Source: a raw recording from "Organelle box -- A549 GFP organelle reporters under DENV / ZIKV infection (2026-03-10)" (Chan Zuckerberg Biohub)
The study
Live human lung adenocarcinoma A549 cells, each well carrying one GFP-tagged organelle marker (NPM1, H2BC21, ACTB, SLC3A2 or G3BP1), are imaged in 3D every 6 h on a spinning-disk confocal, in two uninfected wells, a Dengue-virus well and a Zika-virus well.

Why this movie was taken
It is one of 16 NPM1 fields from the Zika well, D1, in a collection that allows organelles to be compared with and without infection; it was not chosen for what it shows. Left: GFP-NPM1, a nucleolus marker, as a maximum projection that may not span the cells' whole depth (gamma 0.7; the brightest parts can saturate). Right: label-free phase, one plane. Four frames, at 0, 6, 12 and 18 h after the first; filming began a few hours after virus was added, exact delay and dose not given. 0.353 µm per pixel in the caption. No channel reports which cells are infected. Cells can move, divide or detach unseen between frames. Bleaching, drift and focus are not corrected. Contrast is fixed across the NPM1 movies. Fields of one well may overlap and are not independent replicates.

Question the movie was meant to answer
In a well given Zika virus, do the distribution and brightness of GFP-NPM1, and the cells' shape and number, change or stay the same over 18 h, and does any change differ from uninfected wells?

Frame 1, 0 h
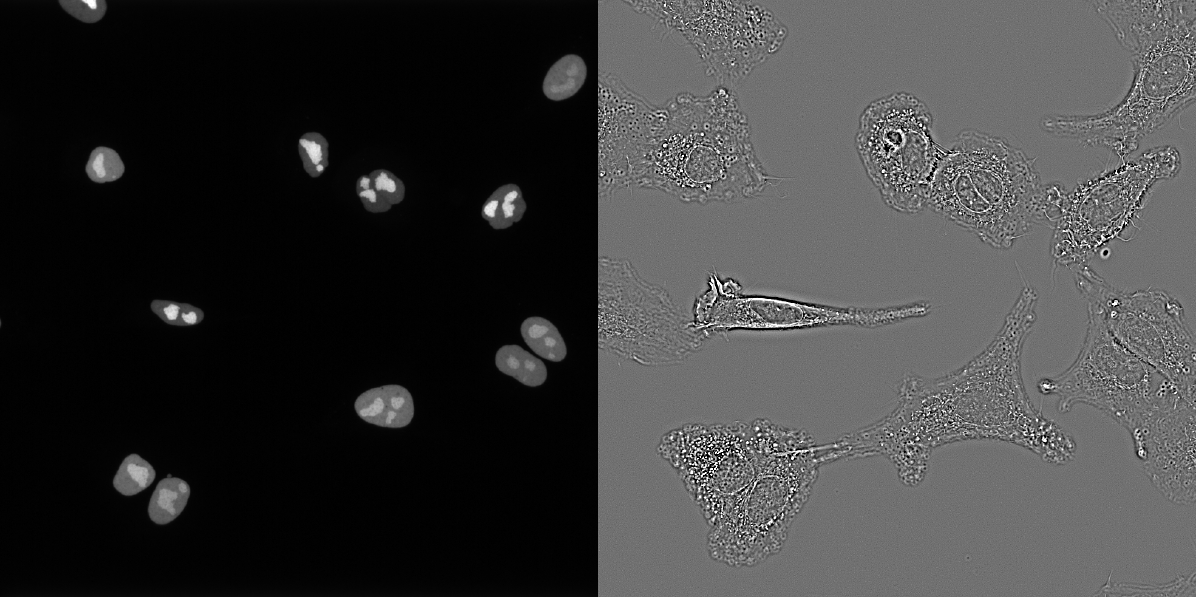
The GFP-NPM1 in these A549 cells marks the nucleolus, specifically its granular component, where NPM1 pentamers condense with rRNA and basic proteins as ribosomal subunits mature. NPM1 exchanges continuously with a nucleoplasmic pool, so its partitioning reflects nucleolar state: in other work, blocking rRNA synthesis rounds nucleoli up or releases NPM1. Zika virus replicates on ER membranes, but its capsid can enter nucleoli, and infected rat neural progenitors hold less NPM1 there (PMC5709411); infection can also vacuolate or kill cells. The movie can test whether nucleoli, cell shape or cell number change in an exposed well; it cannot show which cells are infected.

At this first time point, nucleoli look intact. Every clearly visible nucleus holds one to a few irregular, lobed NPM1 bodies, with no obvious cytoplasmic pool. Partitioning already differs between cells: several smaller nuclei concentrate NPM1 about fourfold in their nucleoli, whereas larger, smooth nuclei keep much more in the nucleoplasm, with only 1.4- to 2-fold nucleolar enrichment. Expression level, cell-cycle stage, nuclear thickness or early infection could contribute. One cell is binucleate: its two nuclei, pressed together along a straight border, look like one lobed nucleus by NPM1 alone. The cells are sparse and mostly well spread; one is drawn into a narrow spindle, probably migrating or retracting, and another has a conspicuous vacuole-like body beside its nucleus. Neither is specific to Zika, and virus was added hours earlier, so this is not a pre-infection baseline.

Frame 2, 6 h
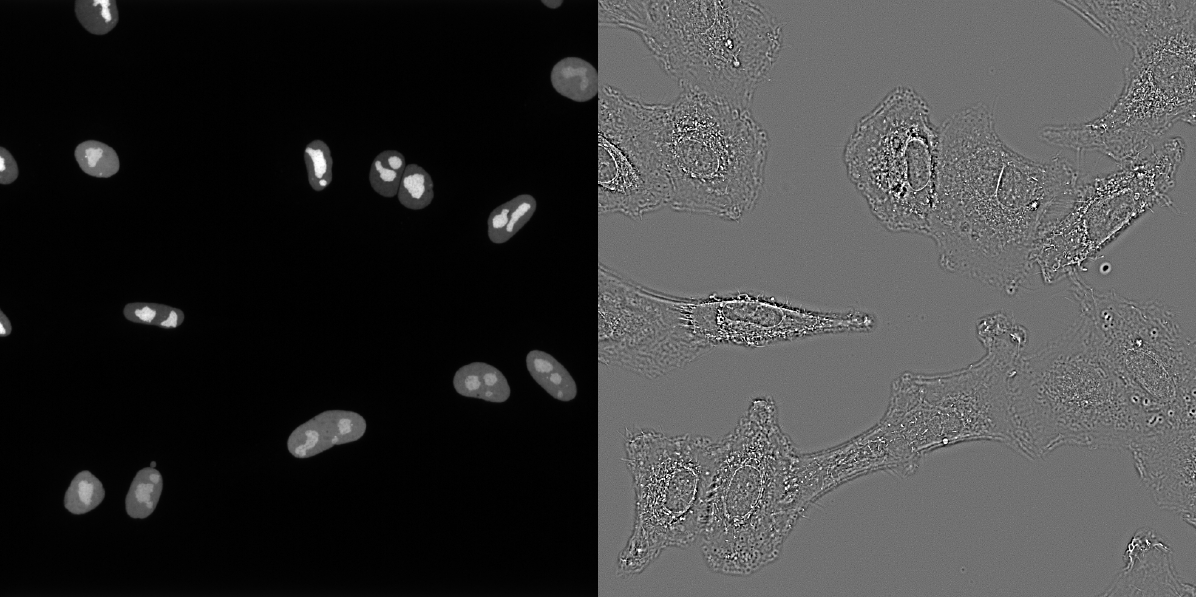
Over these 6 h the cells rework their shape while nucleolar organisation holds. GFP-NPM1 stays in lobed bodies with no cytoplasmic release, and the contrast between cells with intense nucleoli over dim nucleoplasm and those with a large nucleoplasmic pool persists. This is a lasting cell-to-cell difference rather than a passing state. Expression level alone explains it poorly: the two groups overlap in total nuclear NPM1, and the pool-rich cells have more in the nucleoplasm but less in the nucleolus, so their nucleoli probably bind NPM1 less strongly.

Nuclei seem to follow the cytoskeleton. One large nucleus lengthens and narrows at the middle as its cell stretches, and an indented nucleus becomes smooth and elongated, so its folds were reversible. The binucleate cell spreads widely and its two nuclei, overlapping before, now lie side by side; their combined projected area grows from about 190 to 310 µm², mostly through separation, with no division needed. The spindle cell shortens its trailing process, and the vacuole-like body is no longer evident.

Three added nuclei are at field edges, fitting migration. No tracked cell is lost, and nothing here points specifically to Zika.

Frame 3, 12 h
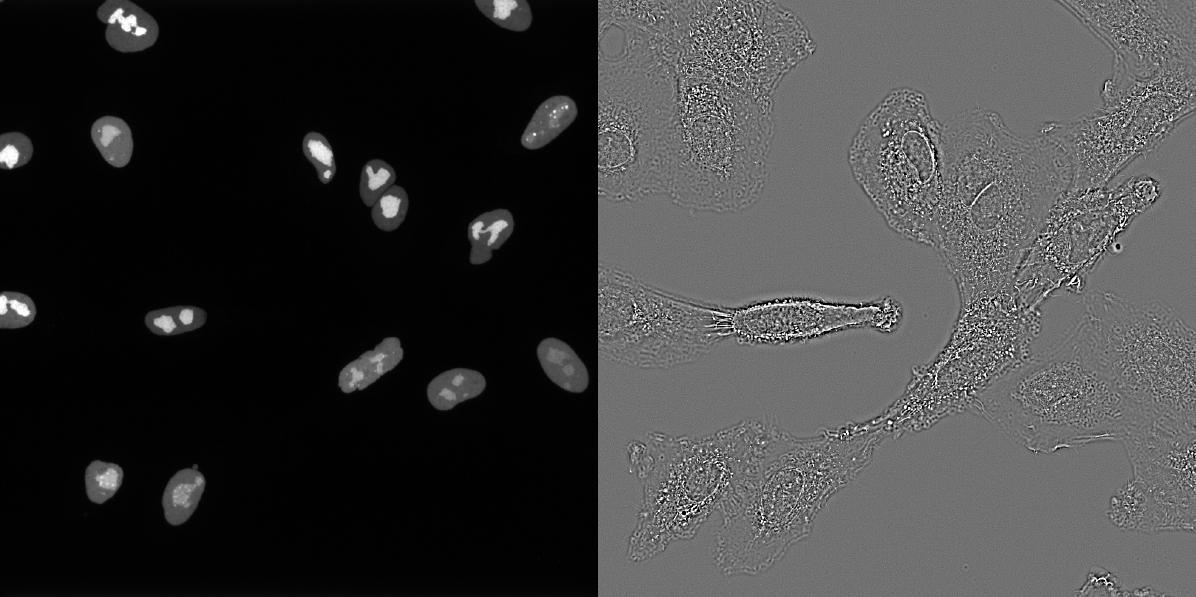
Nucleolar organisation now begins to diverge between cells. Most nucleoli stay compact and NPM1-rich, but some nuclei that already held a large nucleoplasmic pool gain small bright NPM1 foci. The clearest, near the field margin, goes from none to about a dozen, several far brighter than its nucleoli. Those nucleoli are not newly lost: they were faint from the start, and most foci lie on or beside them. NPM1 is therefore condensing locally within weak nucleoli, perhaps through nucleolar stress; a recent mitosis is unlikely, because this is still one large nucleus with unchanged total NPM1. The previously stretched nucleus gains finer granules, and two neighbouring nuclei develop punctate nucleoli, so the change is graded across four cells. Infection is possible but cannot be assigned, and NPM1 does not visibly enter the cytoplasm.

The previously stretched nucleus also becomes wrinkled as its cell draws into a narrow, dense column, consistent with lost tension slackening its envelope. Another nucleus extends a nucleolus-free protrusion that still contains nucleoplasmic NPM1, probably a bulge or lobe squeezed out under force. Its two nucleoli are now bridged, suggesting partial fusion, although overlap in projection could contribute.

The abutting nuclei stay paired in one cell. All followed nuclei remain, so nothing shows widespread death or division.

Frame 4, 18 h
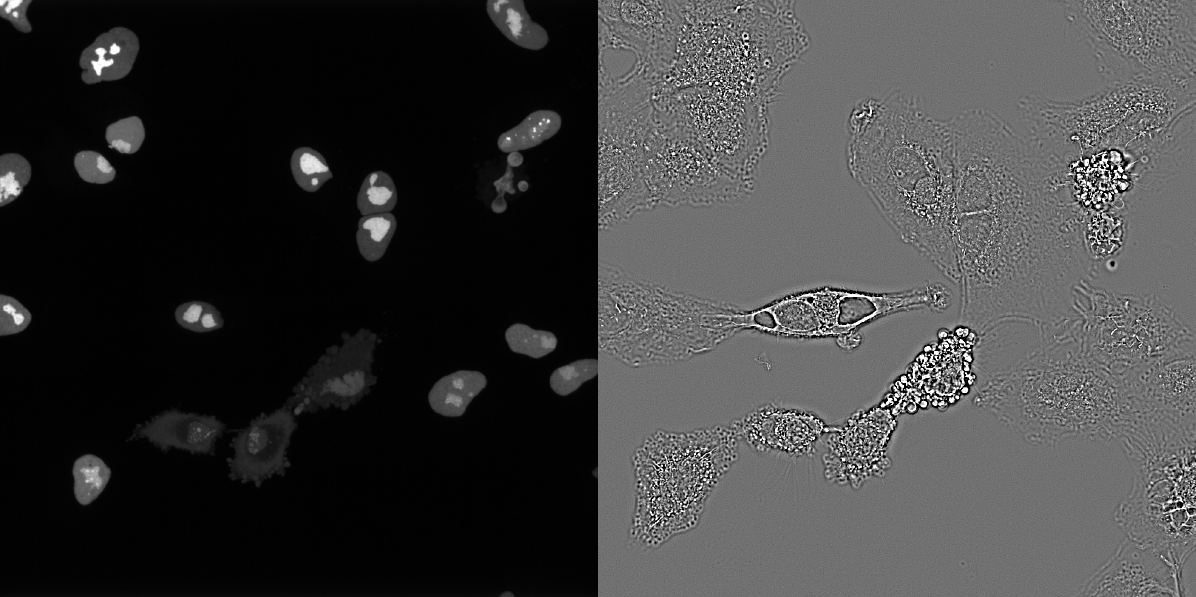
Death and division now occur side by side. The cell that had contracted around its wrinkled nucleus is covered in blebs, and GFP-NPM1 fills its cytoplasm, implying that nuclear confinement has failed. The cell whose nucleus bulged has probably collapsed into a granular cluster where NPM1 remains in small, dim globules, as expected of apoptotic nuclear breakdown. Their projected NPM1 signal falls to about 43% and 25% of the 12 h value, while most tracked intact nuclei change little, so bleaching is not the main cause.

Cytoplasmic NPM1 does not always mean death. Two similar cells joined by a thin bridge replace one neighbour, carrying diffuse NPM1 around small nuclei about twice as bright as their cytoplasm and speckled with foci. Retraction fibres mark where the parent had spread. They are most likely new daughters still reimporting NPM1 and rebuilding nucleoli; ragged edges alone do not indicate injury. Another cell, beside the left-hand group, is replaced by two small nuclei with matching NPM1 and nucleoli facing each other, strong evidence of a division. A matched pair near the opposite margin may be a third, although entry from outside remains possible.

The spindle cell develops large vacuoles flanking its nucleus, the larger about 13 µm long; the nucleus shrinks, yet its nucleoli stay compact. A cell at the field edge also fills with clear compartments. Zika can cause ER-derived vacuolation in other cells (PMC6971992), but infection here is unknown. The nucleus with NPM1 foci persists in a spread cell, so the foci did not herald rapid death.

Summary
NPM1 concentrates in the nucleolar granular component while exchanging with a nucleoplasmic pool, so its location reports both nucleolar state and nuclear confinement. At 0-6 h these A549 cells remodel their shape and their nuclei deform with them, yet NPM1 stays in lobed nucleoli. Cells differ persistently in NPM1 partitioning, and since total signal overlaps, expression level alone does not explain it. By 12 h, one pool-rich nucleus with faint nucleoli shows about a dozen bright NPM1 foci, and three others become finely punctate. One of these is wrinkled within a contracting cell; a separate nucleus with compact nucleoli extrudes a bulge.

By 18 h, the contracted cell is blebbed and NPM1 fills its cytoplasm. The cell with the bulged nucleus has probably fragmented. Two bridged cells also carry cytoplasmic NPM1, most likely as new daughters; another nucleus has been replaced by two, and a third such pair is possible. The spindle cell becomes strongly vacuolated with compact nucleoli, and a cell at the edge is vacuolated too. Most other cells remain spread with nuclear NPM1, so the late changes are confined to a few cells.

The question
Partly. In this field, most cells keep NPM1 in nucleoli throughout, but a minority change. Foci appear at 12 h; cytoplasmic NPM1, blebbing, fragmentation and vacuolation appear at 18 h. Most tracked intact nuclei keep a similar total signal, so bleaching does not explain the dimness of dying cells, although spreading through depth and degradation cannot be separated. Visible nuclei rise from about 13 to 18, not counting the dying cells, through edge migration and divisions, so this is an unreliable measure of growth.

Three uninfected fields allow only a limited comparison. Paired daughters with cytoplasmic NPM1 occur there and regain nuclear NPM1 within 6 h, so that feature is not infection-specific. I did not see large vacuoles, a blebbed cell filled with NPM1, or bright foci over weak nucleoli there; similar foci occur in another field of the Zika well. These differences are suggestive only: fields are few, infected cells are unmarked, and filming began after exposure. In other work, wild-type A549 cultures given a low Zika dose kept their confluency for six days (PMC7349056), so early deaths need not be viral.

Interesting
1. NPM1 fills the blebbed cell at 18 h while a nucleus with nucleolar signal remains. Nuclear confinement may fail before nucleoli fully disperse, with the plasma membrane still retaining protein. Leakage is fairly certain, the order is not. Test with minute-scale imaging of NPM1, a nuclear-import reporter, caspase activity and a membrane-impermeant dye.

2. NPM1 foci persist from 12 to 18 h on nucleoli that were faint from the start, while the cell stays spread. One large nucleus with unchanged total NPM1 makes a recent mitosis unlikely, and a lasting nucleolar-stress state plausible. The foci are clear, their cause is not. Test with nascent-rRNA labelling, fibrillarin and UBF staining, and viral-antigen staining.

3. The spindle cell gains large vacuoles beside its nucleus by 18 h, without nucleolar dispersal. Cytoplasmic injury may be uncoupled from nucleolar injury, through Zika-induced ER swelling (known in other cells, PMC6971992) or infection-independent macropinocytic or endolysosomal swelling. Vacuolation is quite certain, a viral cause is speculative. Test with ER and endolysosomal markers, dextran uptake and envelope staining, against uninfected wells.

